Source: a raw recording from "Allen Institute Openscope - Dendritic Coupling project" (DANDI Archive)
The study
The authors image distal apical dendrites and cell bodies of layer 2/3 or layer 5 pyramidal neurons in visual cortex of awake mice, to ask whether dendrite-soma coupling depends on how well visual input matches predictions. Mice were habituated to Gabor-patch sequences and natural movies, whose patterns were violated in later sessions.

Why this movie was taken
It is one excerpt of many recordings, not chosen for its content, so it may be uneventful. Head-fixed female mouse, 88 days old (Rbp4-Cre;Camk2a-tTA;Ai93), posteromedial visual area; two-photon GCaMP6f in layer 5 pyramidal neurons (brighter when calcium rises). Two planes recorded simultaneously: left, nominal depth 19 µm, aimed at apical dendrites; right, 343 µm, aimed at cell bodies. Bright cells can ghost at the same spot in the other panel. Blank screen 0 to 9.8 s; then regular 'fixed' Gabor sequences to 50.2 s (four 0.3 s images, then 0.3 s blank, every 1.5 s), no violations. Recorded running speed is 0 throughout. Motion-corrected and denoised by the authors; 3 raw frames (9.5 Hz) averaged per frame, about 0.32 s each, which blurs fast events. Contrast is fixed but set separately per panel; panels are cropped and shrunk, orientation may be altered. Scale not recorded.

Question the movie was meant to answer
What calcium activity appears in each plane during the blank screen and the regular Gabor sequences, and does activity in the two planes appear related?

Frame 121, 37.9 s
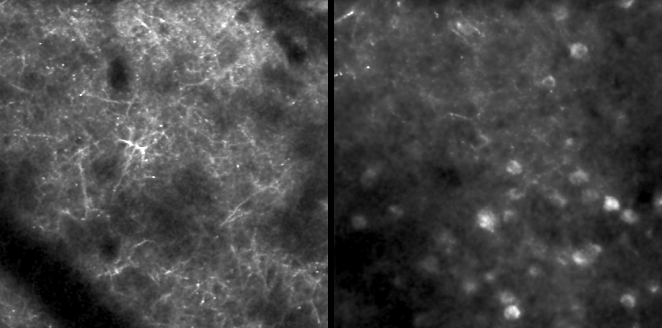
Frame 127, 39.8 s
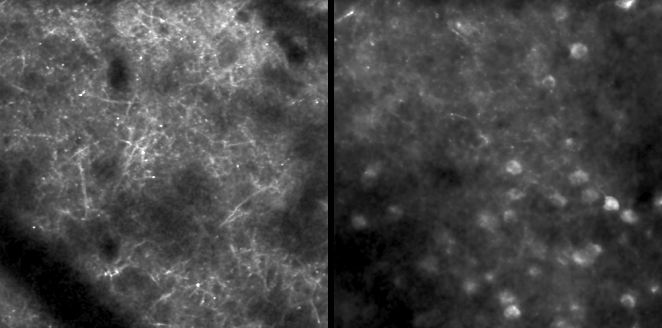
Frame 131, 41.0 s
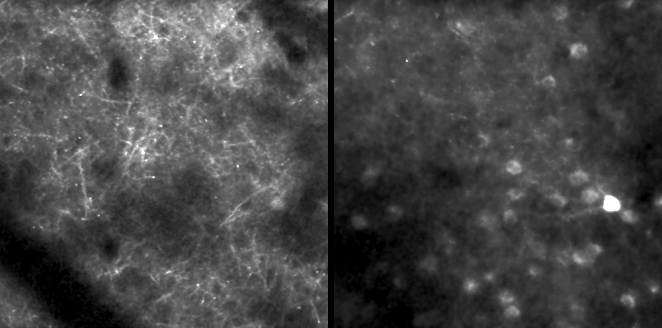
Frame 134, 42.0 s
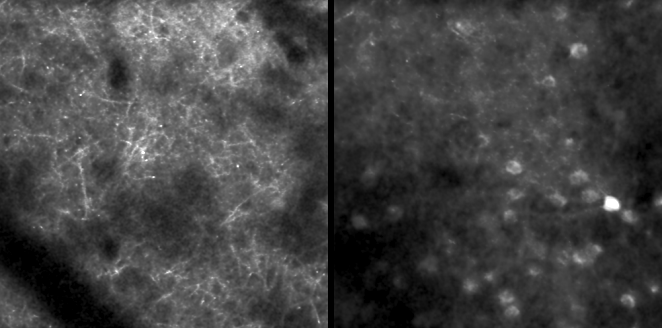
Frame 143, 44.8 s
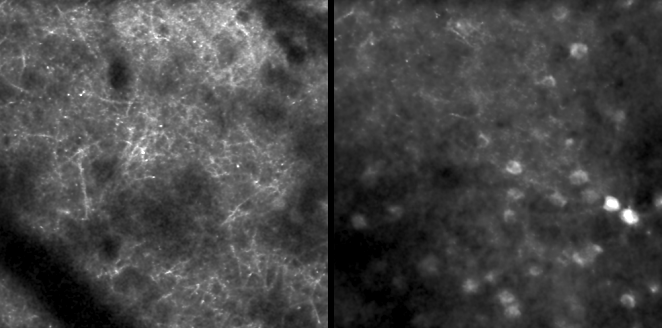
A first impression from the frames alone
The same superficial branches light weakly with a first somatic burst and strongly with the next, larger one. Seen: the soma saturates at 41.0 s, while the L-shaped and hooked branches brighten only weakly at 41.3 s. At 42.3 s the soma's saturated area grows and its superficial ghost becomes brighter than before, and the same branches flash. Inference: tuft entry may depend steeply on burst strength, or on a second burst arriving soon after the first. Established: back-propagating spikes can attenuate along the trunk, and bursts can trigger tuft calcium spikes. Because the soma saturates the display, the ghost gives a better amplitude estimate than the soma itself.

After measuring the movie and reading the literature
Similar cell-body bursts light distal dendrites very differently
In one layer 5 neuron, two bursts 1.3 s apart were alike at the cell body but differed three- to six-fold in its far branches, and in a recording three days earlier one burst filled those branches while later ones, two of them of comparable size at the cell body, left them dark.

What the claim needs and lacks comes first. Undenoised data, a traced trunk and evoked graded bursts were not available. The tuft-filling burst three days earlier was also that day's largest, so an amplitude threshold within a day is not excluded. The evidence is one cell and few bursts.

Seen: a layer 5 soma in mouse area PM fired twice, 1.3 s apart. Branches near the surface rose weakly, then strongly. With a mask taken from another day, the rise was 34 then 109 units, 3.2-fold, both above every control. Masks drawn on the second burst gave 4.5 to 5.8, which selection inflates. The soma changed less: the ghost by 1.3 to 1.4, an unsaturated deep ring by 1.0, another by 1.1, and a basal process was brighter in the first burst. The first reader's observation is confirmed, but 'larger' second burst holds only for the ghost.

The first reader suggested burst strength or a preceding burst. In rec_15985378 the same tuft map appeared with the same soma (map correlation 0.62 at zero shift) in 1 of 7 somatic events. It was the first, and so a preceding burst is neither required nor enough. Of the six dark events, two were small, one was contaminated by a neighbour and one was slightly under the first main-movie burst by ghost. Two were as large as the main-movie bursts or larger by both measures, and both were dark. Strength alone therefore fits poorly across days, if gain was similar; background levels were. Rank correlation over seven events is uninformative (0.18, p 0.70). In rec_15985474, 0 of 4 weaker windows showed the tuft. A neighbouring cell behaved proportionally, against extra steepness there.

Inferred, untested: tuft entry depends on dendritic state, for example apical input, inhibition, spike pattern or history. Which one is unknown.

Could processing make this? Averaging three frames blurs spikes within a burst, so bursts of equal calcium may differ in spike frequency, which is a real possible cause. The authors' denoising may suppress weak thin branches, and ramps before events suggest it mixes time; this could exaggerate the 3.2-fold contrast, but seems unlikely to erase a tuft response of 327 to 4. Clipping affects the soma, hence the unsaturated measures. A single superficial plane sees only part of the tuft, and a 50 s excerpt limits event counts.

Nearest known work, opened: Francioni et al. (PMC6974354), who report about 40% of somatic events missing from the tuft, including some large ones. What remains new is only a same-cell example over two days. No publication of this dataset was found.

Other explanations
A. Steep or threshold dependence on burst amplitude alone (reader's first idea), 25%. For: the strongest burst of each movie gave the strongest tuft response. Against: annulus equal and basal process brighter in main burst 1; +362 ghost gave no tuft on one day while +299 gave a strong one on another.
B. A preceding burst boosts tuft entry (reader's second idea), 5%. For: main movie order only. Against: in rec_15985378 the first burst filled the tuft and the 6 later events did not.
C. Processing or indicator nonlinearity creates much of the difference, 10%. See the full report. For: traces ramp for about 10 frames before large events. Against: shallow-to-absent tuft response at soma sizes that fill it elsewhere, and resolved troughs at 133-134.
D. Branches belong to another cell that happened to co-fire, 5%. Against: weak co-activation at burst 1 above all controls and the same map with the same soma on another day.
Side lead, untested: tuft nearer its peak than the ghost in the first frame (about 80-90% vs 40-45% at frame 135; 41% vs about 5% at frame 107). Fits a tuft-led event or faster kinetics of thin branches.

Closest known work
Nearest, opened: PMC6974354 (Francioni et al. 2019). Same: soma, trunk and tuft calcium in V1 layer 5 cells of awake mice; whole-tuft events; about 39-40% of somatic events missing from the tuft, mainly small ones; and 'relatively large calcium transients in soma and proximal trunk that were not detected in the distal compartment', for which they suggest active inhibition along the trunk. Differs: V1 not PM; passages read do not compare successive bursts or follow one cell over days, and a word search for history or inter-event dependence found nothing. Left as new: only a single-cell, across-day example.
PMC10860604 (opened in part): reviews context-dependent coupling, no same-cell data.
PMC4358988, PMC8425515 (not opened; abstracts): mechanistic leads only.

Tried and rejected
Six-fold branch ratio: inflated by selecting pixels on burst 2; independent mask gives 3.2. Neighbouring soma 2 as a replicate: its ghost differs between events (16 vs 224, ratio 0.07) as much as its tuft (0.02-0.20), so it is proportional and goes against extra steepness in that cell. Saturated area as a size measure (clipped). L-shape and hook alone (crossed by other cells). Focus loss: plane shift 0.1 px or less; structure correlation 0.95-0.98 at the silent bursts, falling to 0.88 and 0.78 at frames 118 and 156 when other branches fire. rec_15985474: register r 0.85, about 18 px shift, smaller events, so weak. Other mice: ghosted somata found but no tuft assigned.

